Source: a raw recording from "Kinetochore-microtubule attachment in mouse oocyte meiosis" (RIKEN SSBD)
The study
The authors ask how the stability of attachments between kinetochores and microtubules is regulated over space and time in meiosis I of mouse oocytes, looking at Aurora B/C kinases and PP2A phosphatase.

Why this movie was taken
It is one raw recording of a set in which oocytes express different PP2A regulatory subunits (B56, B55 or PR72), each fused to three mEGFPs, so that their distributions can be compared. It was not chosen for what it shows. This oocyte expresses B56 (by file and folder name; isoform not given); no drug or other treatment is recorded. Left panel: confocal fluorescence, maximum projection of 17 planes 1.5 µm apart, so depth is lost; green is the B56 fusion, magenta is H2B-mCherry (chromosomes). Right panel: transmitted light, middle plane only. 66 frames, about 15 min apart, 0 to 976 min; 0.068 µm per pixel, 30 µm field. The stage at the first frame is not recorded. Whole-field jumps are probably the microscope re-centring. Images are smoothed, gamma 0.8, with one fixed contrast per channel, so weak signal may be mostly background; bleaching is uncorrected.

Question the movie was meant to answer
Where is the B56 fusion relative to the chromosomes, and does its distribution change over the recording?

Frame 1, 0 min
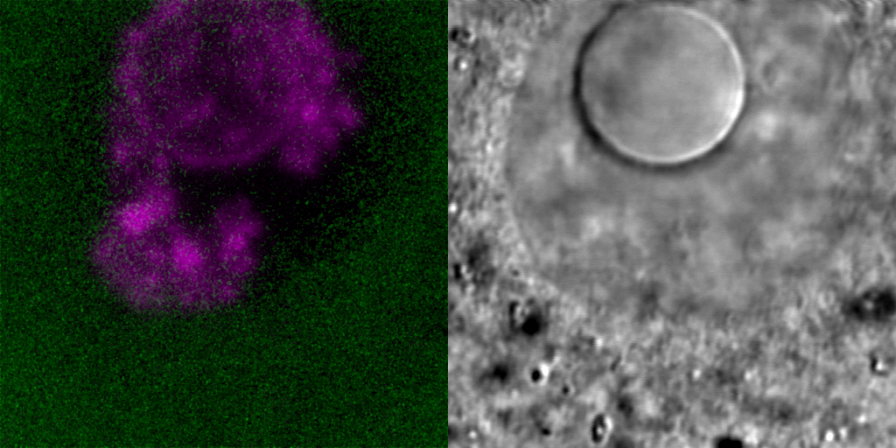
This is a fully formed mouse oocyte still arrested in prophase I: its large nucleus, the germinal vesicle, is intact, with a smooth zone in transmitted light set off from granular cytoplasm and one round nucleolus about 11 µm wide. H2B-mCherry shows chromatin as uncondensed clumps, some spread through the nucleus and some following the nucleolar edge as a thin rim; in other work, such a rim accompanies readiness to resume meiosis. No separate bivalents can be resolved.

On resumption, Cdk1 activity normally breaks down the nuclear envelope, the chromosomes condense into bivalents, and a spindle assembles without centrosomes. Kinetochores then attach to microtubules over several hours. Aurora B/C destabilises attachments by phosphorylating kinetochore proteins, and PP2A counteracts it. B56 subunits direct PP2A to its targets, through BubR1 at kinetochores and, in mouse oocytes, through Sgo2 at centromeres, where PP2A protects cohesin (PMC7072534). This recording tests where B56 goes as attachments form.

For now, B56-3mEGFP is diffuse in the cytoplasm and clearly excluded from the nucleus: displayed signal there is only about a fifth of that in the cytoplasm, without foci on chromatin. The nuclear envelope probably keeps this large fusion out, so chromosomes would meet most of this B56 only after envelope breakdown.

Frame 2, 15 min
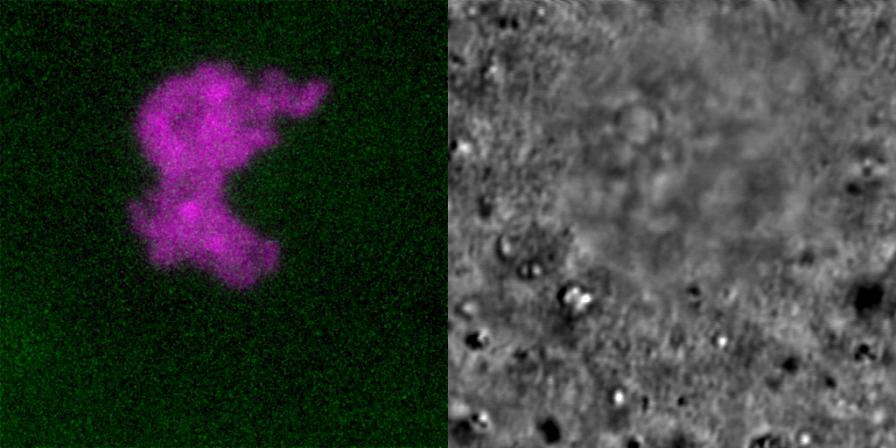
The oocyte has resumed meiosis: its nuclear envelope has most likely broken down within this interval. The large nucleolus is gone and the nuclear border has faded, leaving a smooth, organelle-poor area where nucleoplasm is probably mixing with cytoplasm. A focus shift alone would not explain the chromatin, which has drawn together from scattered clumps into one brighter, lobed mass about 15 µm long. Rising Cdk1 activity probably drives all three changes: lamina and nucleolus disassembly, and condensin-based compaction. The upper lobe has a dimmer centre, perhaps where chromatin surrounded the nucleolus. Bivalents are still not separable.

B56-3mEGFP has not merely entered the former nuclear area but is now somewhat higher there, over and around the chromatin, than in the granular cytoplasm, reversing the earlier exclusion. The nuclear barrier therefore no longer holds it back, and PP2A-B56 could now reach the chromosomes. The organelle-poor zone may simply leave more space for a soluble protein, so this need not mean binding. No foci appear on the chromatin, so any kinetochore recruitment is below detection.

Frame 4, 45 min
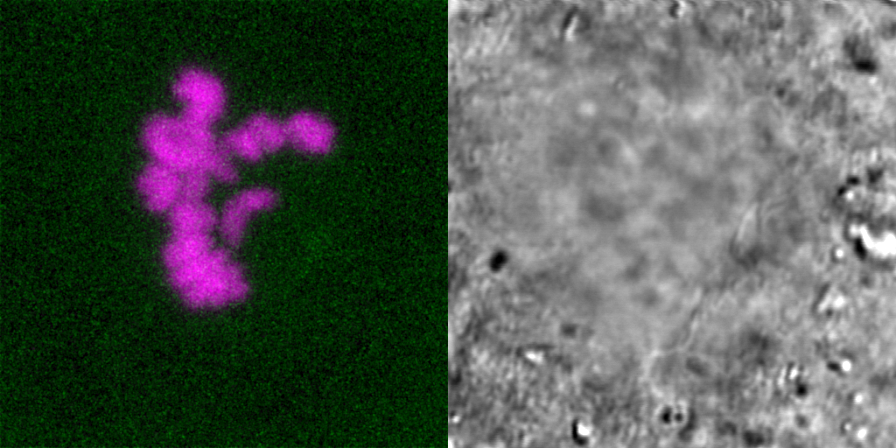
The oocyte is compacting its chromatin into individual chromosomes, probably as Cdk1-driven condensin activity continues after envelope breakdown. At 30 min the chromatin was still a lobed mass with a dim centre. By 45 min it has resolved into brighter, smooth-edged bodies about 3 µm wide, and a curved piece, perhaps one bivalent, stands nearly free. Fewer lumps than the 20 bivalents of a mouse oocyte are visible, so several must still overlap or touch. The group remains about 16 µm long and irregular, with no sign yet of the ordering a bipolar spindle would impose.

The organelle-poor area persists, and thin wavy lines along its edge are probably folded remnants of the nuclear envelope, which supports breakdown.

B56-3mEGFP stays slightly raised in a broad zone around the chromosomes, with no foci on them. A small hazy patch near the edge of that zone barely exceeds noise, so I would not assign it to a structure yet. PP2A-B56 can probably reach the chromosomes, but detectable kinetochore enrichment has not followed, though strong H2B signal could mask faint foci.

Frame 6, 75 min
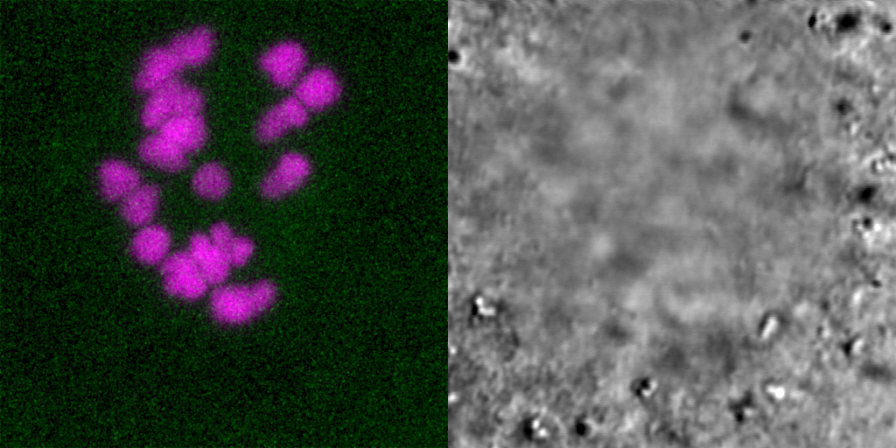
The oocyte has individualised most of its chromosomes and is spreading them apart. By 60 min gaps had opened through the mass, and by 75 min many bodies, each about 2.5-3 µm wide and probably single bivalents, stand free or just touch, while a few clusters still overlap. The group has grown from roughly 16 × 13 to 20 × 15 µm, so compaction alone cannot explain the change. The bivalents now surround a sparse centre; the dim one inside it may lie at another depth.

In other work on mouse oocytes, microtubules growing without centrosomes form a ball whose forces move chromosomes to its surface. That is probably happening here, but tubulin is unlabelled, and no spindle axis is evident. Stable end-on attachments would not be expected yet.

B56-3mEGFP is diffuse but now roughly a third brighter in the area the bivalents enclose than just outside it, so B56 is mildly concentrated where the microtubule ball should lie. Binding to spindle material and simple filling of organelle-poor space would look alike. There are no foci on the separated bivalents, making masking by crowded chromatin a less likely explanation. The envelope folds are no longer visible in this plane.

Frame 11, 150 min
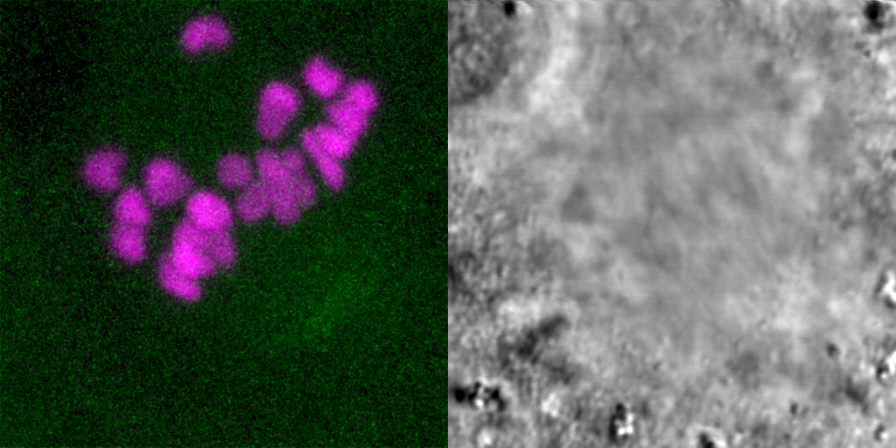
The chromosomes are becoming ordered, the first sign that the spindle probably has an axis. Until 135 min the bivalents only spaced out further, forming an open ring about 18-21 µm across, as expected if they ride on the surface of a microtubule ball. By 150 min most lie in a bent band about 20 µm long, while one body, probably a bivalent, remains several µm away.

In other work, the ball elongates into a bipolar spindle and bivalents gather in a belt around its middle, mostly before stable end-on attachment. That is probably starting here. However, a ring turning edge-on would look similar in projection, so both movement and rotation may contribute. Biorientation cannot be inferred.

B56-3mEGFP still forms no foci on chromosomes. Until 135 min it stayed modestly raised throughout the area the ring encloses, increasingly toward one side. A faintly streaked haze now stands above background on that side of the band, some 7 µm from it. It may mark spindle or pole-region material, but this needs to persist in later frames.

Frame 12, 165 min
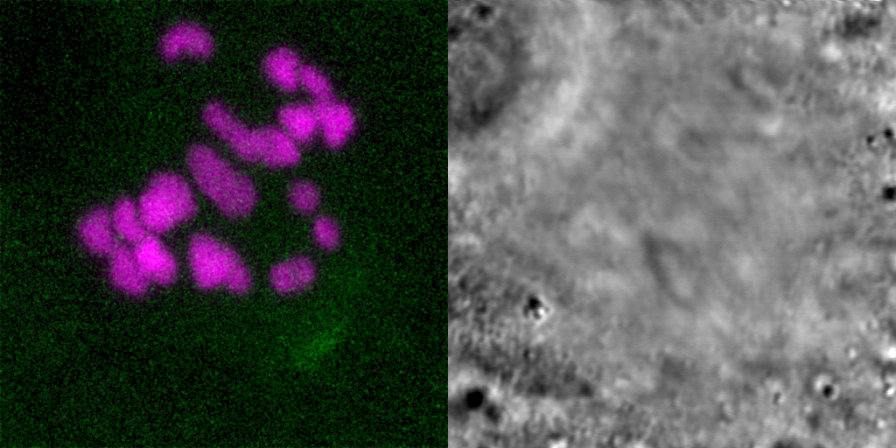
The bivalents are still being pulled about rather than settling into a belt. Several bodies now lie off the band on the side facing the B56 haze, so the group again partly encloses a gap. The ordering at 150 min was therefore looser than I implied, or partly a matter of viewing angle. The outlying bivalent has not joined.

Some bodies near the middle now look elongated, one about 6 µm long, with long axes across the band and roughly toward the haze. Microtubule forces may be turning or stretching bivalents along an emerging spindle axis, but end-to-end overlap or rotation could look similar, and this does not show stable attachment.

The B56-3mEGFP haze has persisted and condensed into a brighter streak about 3 µm long, some 5 µm from the nearest chromosome. That strengthens the case for a real structure, possibly pole-forming material collecting B56. Only one is visible, and chromosomes still show no foci.

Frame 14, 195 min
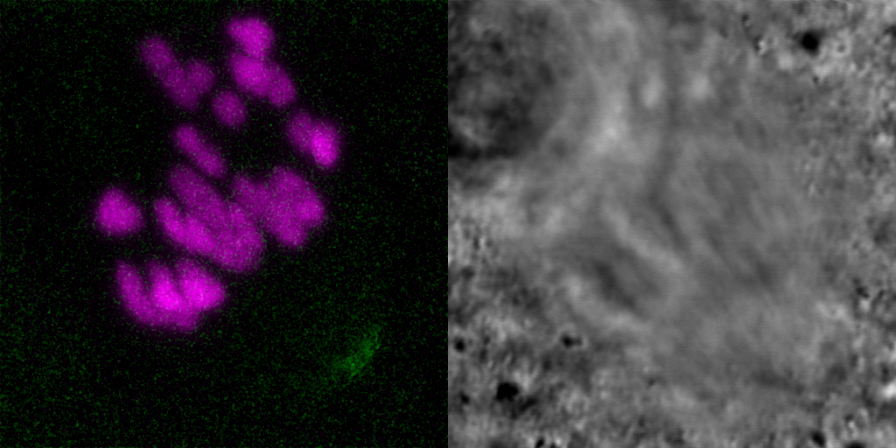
The oocyte now has a recognisable spindle axis, and the bivalents are orienting along it. By 180 min most elongated bodies had turned parallel, pointing toward the B56 streak, and at 195 min they still do, within a looser band about 20 µm long lying across that axis. Fine parallel striations in transmitted light run the same way, probably microtubule bundles. This suggests bivalents are being pulled lengthwise by spindle forces, though several remain off the band. One thin body, nearly 8 µm long at 180 min, has no equally long successor, so it may have been stretched briefly or been two overlapping bivalents.

The B56-3mEGFP streak is now about 4 µm long, lies across the axis, and has moved from roughly 5 to 8 µm from the nearest chromosome. Both fit pole material pushed outward as the spindle elongates, strengthening the pole interpretation. No opposite pole signal is visible; it may lie outside the imaged volume. Chromosomes still show no B56 foci.

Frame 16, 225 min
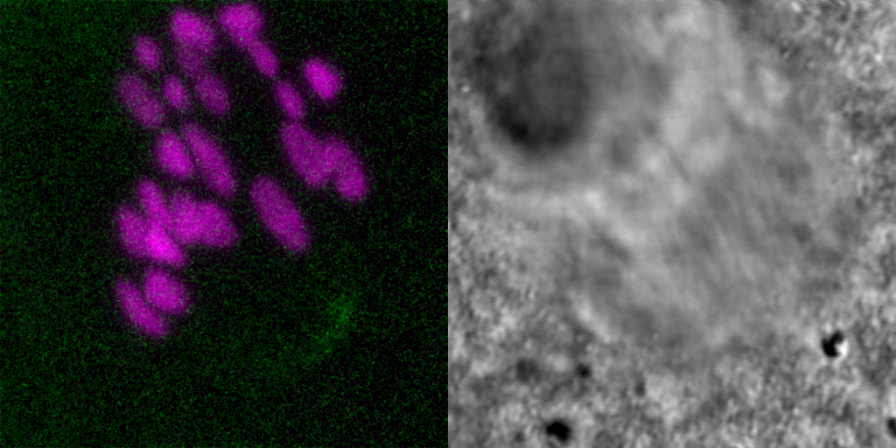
The bivalents are now sorted into separate, mostly parallel bodies along the spindle axis, probably because microtubules of a more ordered array are pulling on them lengthwise. By 225 min the middle clump of 195 min has opened out and I count about 20 bodies, close to the expected 20 bivalents. Parallel striations in transmitted light follow the same axis. The bivalents have not congressed: they form two uneven rows about 7 µm apart, and one bivalent, about 6 µm long, lies on the side facing the B56 streak. The rows could be the near and far sides of a belt seen obliquely, so stretch does not prove biorientation.

The B56-3mEGFP streak still lies across the axis on that side, supporting a pole, but is fainter, as diffuse cytoplasmic signal has risen slightly. The gap to the nearest chromosome is back to about 5 µm, so the earlier widening partly reflected chromosome movement and is weaker evidence of spindle elongation. No chromosomal foci are visible.

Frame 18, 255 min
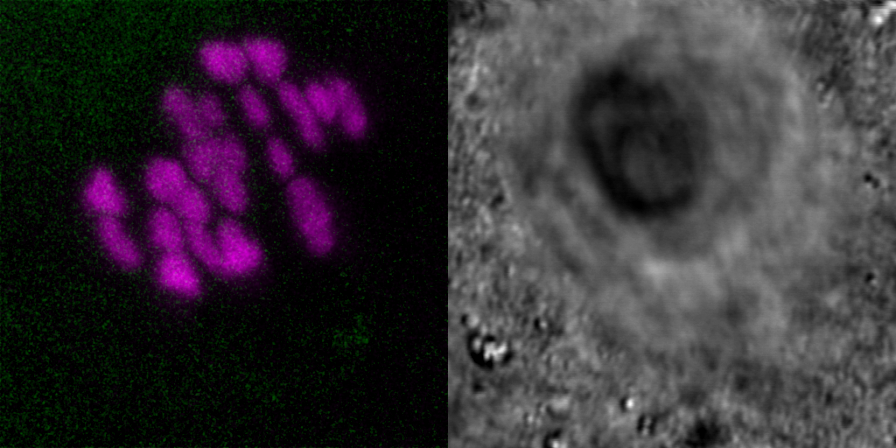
The bivalents are still being repositioned within the spindle while keeping its axis; they are not yet settling at the equator. At 240 min they stood in loose clusters around open gaps, and by 255 min dimmer bodies fill the middle. The two rows at 225 min were therefore temporary or a product of viewing angle. The set still spans roughly 15 µm along the axis, so congression has advanced little.

Most bodies remain parallel, and the isolated bivalent facing the B56 streak has stayed about 6 µm long throughout. Such persistent alignment suggests sustained lengthwise pulling, probably through kinetochores or lateral microtubule contacts, but not necessarily stable biorientation.

The B56-3mEGFP streak has shrunk and dimmed but has not been lost: at 255 min a patch about 3 µm long still stands clearly above the local background, some 6 µm beyond the nearest bivalent. B56 may be leaving the pole, but the transmitted-light plane has also changed and the surrounding signal is uneven, so the pole may be moving out of the imaged depth. B56 still forms no foci on chromosomes.

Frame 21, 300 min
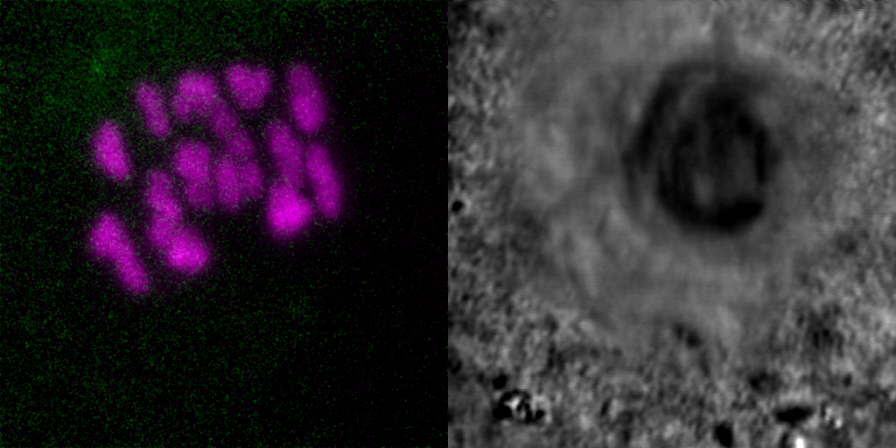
The spindle now probably has two opposite poles, with the bivalents drawing in between them. A second faint B56-3mEGFP patch, barely visible at 285 min, is clearer at 300 min. It lies about 4 µm beyond the chromosomes, on the side opposite the first streak, which lingers only as a near-noise haze. The two lie some 21 µm apart, roughly along the bivalents' axis. The new patch sits in uneven background, so it needs to persist, but it makes a shift in imaged depth at least as likely as B56 loss to explain the first streak's fading.

Along the axis the group first stayed about 16-18 µm deep, then narrowed to roughly 13 µm by 300 min. The bright, rounded bivalent that stood alone at 285 min rejoined its neighbours, and the long one seen earlier now lies within the group. This fits early congression by lateral gliding or kinetochore pulling, though tilting could contribute. No tight plate has formed, and bivalents still show no B56 foci.

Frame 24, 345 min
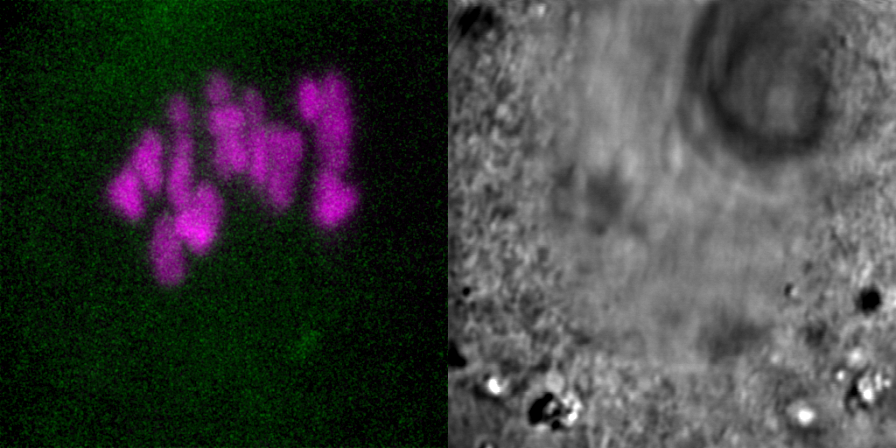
The spindle is keeping its two-sided organisation, but its bivalents have not congressed. The first B56-3mEGFP streak, nearly lost at 300 min, is clear again by 345 min, about 8 µm from the nearest chromosome. A broader haze lies on the opposite side, roughly 24 µm from the streak. The streak's return argues against lasting loss of B56 from that pole and favours movement in and out of the imaged depth, although the haze is too diffuse to mark the second pole securely.

Most bivalents now point along this axis, and faint parallel striations in transmitted light agree. A thin body, nearly 8 µm long, may be a bivalent under tension or two lying end to end. The group still spans about 13 µm along the axis, with bodies remaining toward the first pole, so the narrowing at 300 min went no further and did not lead to a plate.

Diffuse B56 signal is higher than at 300 min, but it has gone up and down repeatedly and is uneven across the spindle, so continued expression cannot be inferred. No chromosomal foci are visible.

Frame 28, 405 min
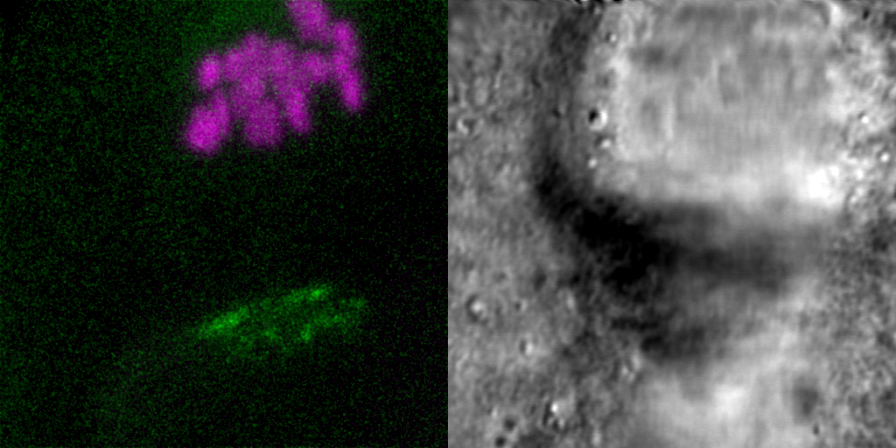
The oocyte has very probably entered anaphase I between 390 and 405 min, splitting its bivalents. At 390 min about 20 parallel bodies still spanned roughly 15 µm along the spindle axis, so sustained lengthwise pulling had not visibly gathered them into a tight plate. At 405 min the visible group carries only about half the H2B signal of 390 min and covers half the area. One edge is cropped, but the missing margin looks too small to account for the rest. This is therefore probably one set of separated homologues, with its partner outside the field.

B56-3mEGFP reports the same event. A small polar streak reappeared by 390 min. By 405 min a far brighter, multi-stranded structure about 11 µm wide lies across the axis, some 10 µm from the chromosomes, where the spindle midzone should be. Parallel strands of that width suit central-spindle microtubule bundles between the two sets. In mouse oocytes the midzone protein MKLP1 appears there at anaphase I (PMC10654508), and in human cells B56-family subunits bind its partner Cyk4 (PMC5586252), so recruitment within 15 min is plausible.

A curved dark boundary now surrounds the chromosomes in transmitted light, perhaps the bulging cell edge. Chromosomes still show no B56 foci.

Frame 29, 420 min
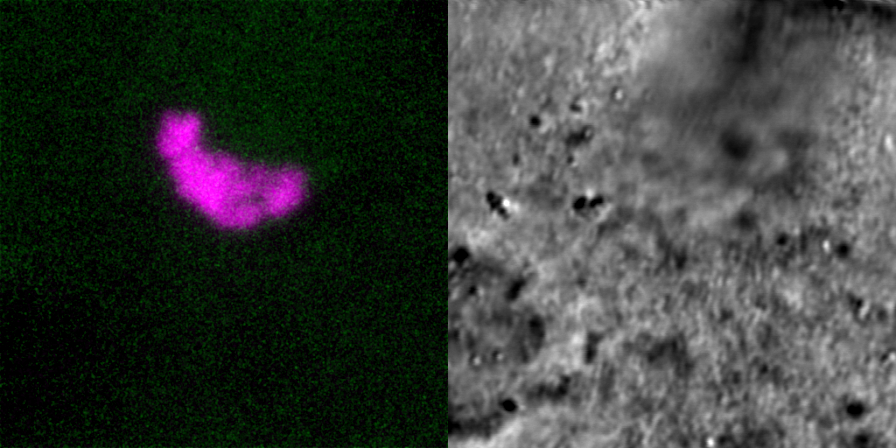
The oocyte is in late anaphase or telophase I, and one set of segregated homologues has packed into a single bright crescent about 10 µm across and 3-4 µm thick, without separable chromosomes. At 405 min individual bodies were still visible. The crescent's H2B signal remains about half that of all the bivalents at 390 min. A congressed metaphase I plate should have kept all of it, so this is very probably a half set rather than a plate. The partner set is not in view, and because the field has jumped, this may be the other of the two sets. Tight clustering of this kind is expected when kinetochore fibres have shortened and the chromosomes have reached the pole region. Faint striations on the concave side suggest spindle material there.

The stranded B56-3mEGFP structure is no longer in the field, as expected if the midzone lies farther away. Diffuse B56 is higher in a rounded zone on the concave side, which probably marks the remaining half-spindle between this set and the midzone. There are no foci on the chromatin, though such dense H2B could hide weak ones.

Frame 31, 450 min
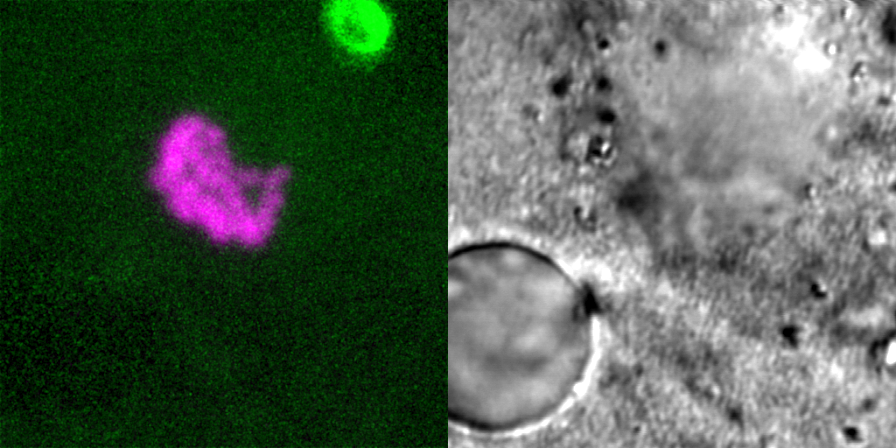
The oocyte is in telophase I: its remaining chromosomes stay together as one compact group, now loosening rather than splitting further. The crescent of 420 min became broader and more open by 435 min and stayed so at 450 min: it is about 9-10 µm across and 4-6 µm thick, with a gap and a thin arm. Its H2B signal has not recovered, as expected for a half set, although some rotation could account for the opening. The chromatin lies near the margin of a smooth, organelle-poor zone, probably spindle territory, on its concave side, and diffuse B56 is higher in that zone.

A very bright B56-3mEGFP body, about 5 µm wide and ring-like, came into view at 435 min, some 8-11 µm beyond the concavity. It lies on the spindle side of the chromosomes, where the midzone should be, and is about half as wide as the strands of 405 min. It is therefore probably the midzone gathered by the closing furrow into a midbody, with the ring perhaps seen partly end-on. In other mouse oocytes, MKLP1 passes from midzone to midbody in the same way (PMC10654508). PP2A-B56 may act there on cytokinesis proteins. No chromosomal foci are visible.

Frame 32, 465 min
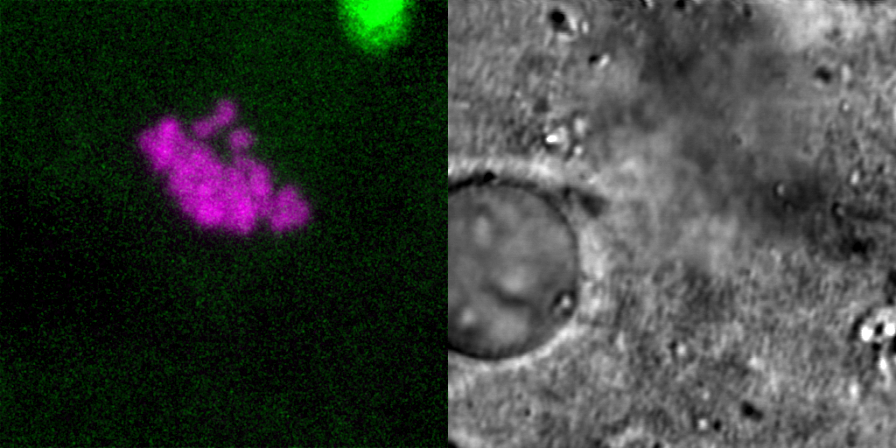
The oocyte's retained chromosomes are beginning to come apart at the edges of the group, probably as they leave telophase I and enter meiosis II, which follows without DNA replication. The gap and thin arm of 450 min are gone. The main mass is now an oblique band about 12 µm long and 5 µm thick. One body hangs at its end and a few small ones, about 1.5 µm wide, lie on the former concave side, facing the B56 body. Newly growing microtubules are probably drawing individual chromosomes out of the band, though rotation could reveal them too. They look smaller than the earlier bivalents, as separated homologues should.

The bright B56-3mEGFP body persists for a third frame, now filled rather than ring-like and partly cropped, about 5 µm wide. Its stability, and its position beyond the chromosomes on the spindle side, fit a maturing midbody. Chromosomes show no B56 foci.

The round body beside the chromosomes excludes both markers, so it is probably a vacuole or injection droplet, not a nucleus.

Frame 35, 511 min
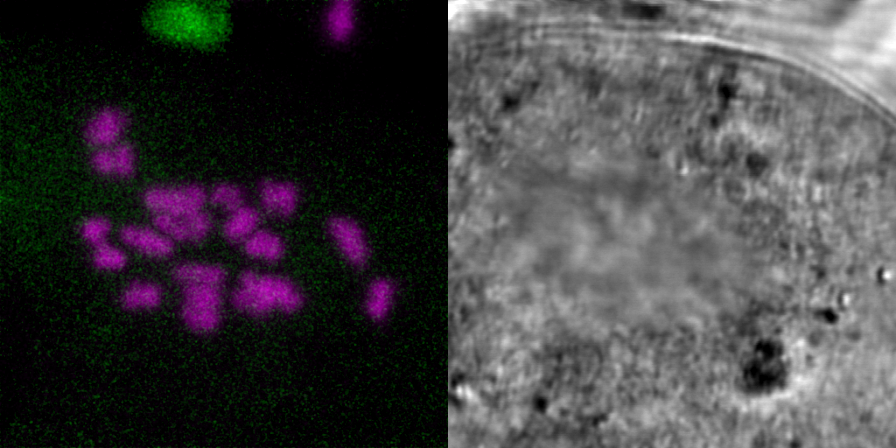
The oocyte is scattering its retained chromosomes as it enters meiosis II, within what is probably spindle territory, a smooth, organelle-poor zone around them. The group frayed into clusters by 480 min, and by 511 min some 17-20 bodies cover about 21 × 15 µm without a common axis. Many are only about 2.7 × 1.7 µm, and their combined area is little more than half that of the bivalents when those were similarly spread out. They are therefore very probably dyads, being moved about by microtubules before a meiosis II spindle has an axis.

H2B-mCherry also marks a body beyond the oocyte margin from 496 min. It is probably first polar body chromatin, which fits the missing half of the H2B signal, although extrusion itself was not seen.

The B56-3mEGFP body, now flattened to about 5 × 3 µm, lies at that same margin, between the oocyte's chromosomes and the outlying chromatin. This is where a midbody or its remnant should sit, at the neck between oocyte and polar body. Diffuse B56 stays within the oocyte, with no foci on the now well-separated chromosomes.

